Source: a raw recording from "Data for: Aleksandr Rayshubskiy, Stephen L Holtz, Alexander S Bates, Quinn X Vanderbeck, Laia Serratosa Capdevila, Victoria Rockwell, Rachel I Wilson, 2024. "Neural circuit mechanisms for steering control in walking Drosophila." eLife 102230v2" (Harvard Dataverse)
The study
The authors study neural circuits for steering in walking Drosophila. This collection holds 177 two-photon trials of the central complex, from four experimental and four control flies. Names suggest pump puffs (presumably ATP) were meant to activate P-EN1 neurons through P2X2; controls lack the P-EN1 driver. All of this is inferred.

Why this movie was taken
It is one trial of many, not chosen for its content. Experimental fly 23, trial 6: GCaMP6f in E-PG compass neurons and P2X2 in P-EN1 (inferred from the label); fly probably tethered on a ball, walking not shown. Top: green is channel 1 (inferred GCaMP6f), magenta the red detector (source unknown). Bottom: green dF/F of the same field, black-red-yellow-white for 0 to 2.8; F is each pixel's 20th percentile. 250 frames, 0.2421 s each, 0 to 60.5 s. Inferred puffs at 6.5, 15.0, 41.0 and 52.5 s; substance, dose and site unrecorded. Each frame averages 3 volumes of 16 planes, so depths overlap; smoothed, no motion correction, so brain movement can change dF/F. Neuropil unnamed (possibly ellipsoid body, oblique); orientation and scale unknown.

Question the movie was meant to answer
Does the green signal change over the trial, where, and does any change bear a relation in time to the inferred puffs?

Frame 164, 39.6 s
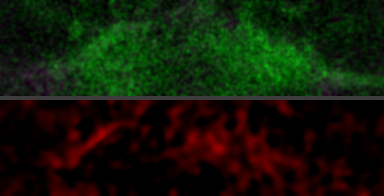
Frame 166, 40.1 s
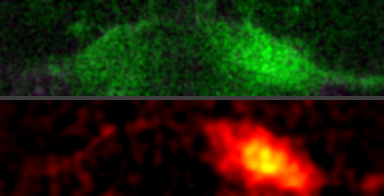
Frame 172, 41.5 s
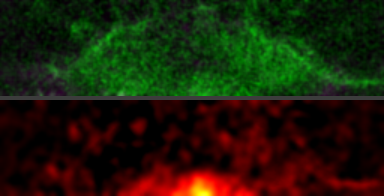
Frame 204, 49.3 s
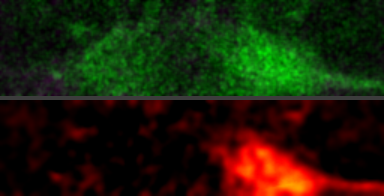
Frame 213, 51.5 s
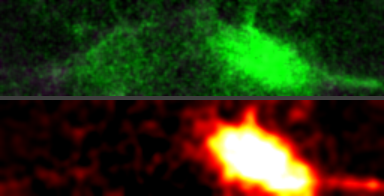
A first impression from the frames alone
A strong E-PG bump ignites in one lobe about 1.2 s before the third and fourth inferred puffs. Seen: the process-bearing lobe rises at 39.8 s and 51.3 s, each about 1.2 s before the inferred puffs at 41.0 s and 52.5 s. The middle rises about 1.7 s after each lobe onset. A weaker episode in the same lobe returns at 5.1 s, about 1.4 s before the first puff, and the middle is already weakly raised at 5.8 to 6.3 s. Puff 2 lacks this: the opposite lobe is weakly active instead. Notes also record a similar lead in another trial of this fly. Known: P2X2 drive cannot act before ATP arrives. Inference: puffs may be triggered by a behavioural or bump state, an unrecorded cue may come before them, or the lobe burst may be a first response if the puff clock is late in this fly. Late times would make the middle a second stage rather than the direct response.

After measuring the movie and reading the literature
Compass bump before puffs likely reflects hand-timed stimulation
In two trials of one fly, the compass-neuron activity bump lit up strongly in one spot about 1.2 seconds before four of six ATP puffs, most likely because the experimenter timed each puff by hand according to where the bump was, as the paper's Methods say.

Three tests would settle the cause and could not be run: the operator's log, the fly's walking, and all other trials of fly 23. The cause below is therefore inferred.

E-PG neurons carry a bump of activity that tracks heading; P-EN1 neurons push it round the ellipsoid body. In this trial the bump brightens in the right, process-bearing lobe shortly before two of four logged puffs.

The event is real. The right lobe rises 1.30 and 1.17 s before puffs 3 and 4, to dF/F 1.65 and 2.60, with the opposite lobe flat and little image movement. The event before puff 1 is weaker, fades before the puff and coincides with image shift; puff 2 has none. In trial 5 of the same fly both puffs are led, by 1.12 and 1.40 s. In all, 4 of 6 puffs follow a large lobe onset within 2 s, against 0.4 expected (p = 0.001, post hoc). All four large events precede a puff, but weaker lobe events often do not (5 of 10 at the lowest threshold). Averaging three volumes per frame blurs onsets by about 0.24 s, too little to create the lead.

The lobe is not the response to ATP. The middle base reaches half-peak 0.3-0.5 s after 6 of 6 pulses, including the one with no lobe event, as the lobe falls. Flies 17 and 22 respond 0.2-0.5 s after 10 of 10 pulses. The clock is sound, and the middle is the direct response rather than a second stage.

So the puff probably depended on the bump. The source paper gives such a rule: the bump jumped to the same location in every trial, and 'we manually timed the ATP injection in each trial to maximize the size of the resulting bump jump'. A lead of just over a second suits a person watching and pressing a button, though that step is untested.

Some measurements go against this. Puff 2 lacks the event. Flies 17 and 22 show no consistent lead. If puffs avoid the landing site, it should be unusually quiet beforehand; with post-puff seconds removed from the baseline, that is weakly so in fly 17 (p = 0.04) but not in fly 22 or fly 23. A bump-dependent trigger is thus shown only as an association, in one fly. Triggering on walking remains possible.

The first reader's observation is confirmed. Its suggestion that puffs were triggered by bump state is supported, not proven; the late clock is contradicted and a hidden cue is unsupported. What makes the lobe flare is unknown. Nearest paper: the source itself. Only the measured lead is left, probably a consequence of protocol; pre-puff activity in this fly should not be taken as a random baseline. Interest is low.

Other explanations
1. Shared behavioural state: puffs triggered on walking or turning, or both follow fly movement. About 0.10 as the sole account. Untested; walking is not in the movie. Overlaps with the best explanation.
2. Late puff clock, lobe as direct ATP response. About 0.02. For: lead of 1.1-1.4 s. Against: middle base follows 6 of 6 pulses, including puff 2 with no lobe event; half-rise in flies 17 and 22 is 0.21-0.53 s after 10 of 10 pulses; data aligned by triggers on one board.
3. Unrecorded cue or pump artefact before the puff. About 0.03. For: tight lead. Against: absent at puff 2 and not consistent in other flies; no such cue found in the passages read.
4. Chance. About 0.02: p about 0.001, but post hoc, one fly, 4 large events.
5. Motion, focus or averaging artefact. <0.01 for puffs 3 and 4; possible contribution to the 5.1 s episode.

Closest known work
PMC12279373 (opened, passages): the source and the nearest known result. Same: preparation, fixed landing site, manual timing to maximise the jump. What is left as new: only the measured 1.1-1.4 s lead and its size, in one fly; a consequence of the protocol if the reading is right.
PMC10881397 (opened, passages): P2X2/ATP stimulation of PFL2 cells in the bridge; different cell type, iontophoresis; no pre-pulse E-PG event in the passages read.
PMC5440168 (not opened; abstract start): neurons that encode heading and angular velocity update the compass.
Green et al. 2019, cited by the source for the method, was searched for and not found.

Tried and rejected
Late clock (latencies). Motion. Repeated frames (none). A pre-puff lobe rise as a general feature of puffed trials (not seen in flies 17, 22, 01). My own supporting argument that landing sites are quiet before puffs in flies 17 and 22: the first version used a baseline containing post-puff responses; corrected, it survives only weakly in fly 17 and fails in flies 22 and 23, so I dropped it as support. Averaging: each frame is a mean of 3 volumes and of all depths, so it can shift an onset by at most about one frame (0.24 s), not 1.2 s; depth overlap could hide where in depth the bump lies, and the field may cut off the lower ring, so a bump could enter the lobe from outside the view. Percentile F0 and display scale cannot create the timing. The excerpt (2 trials of fly 23) could exaggerate the frequency.

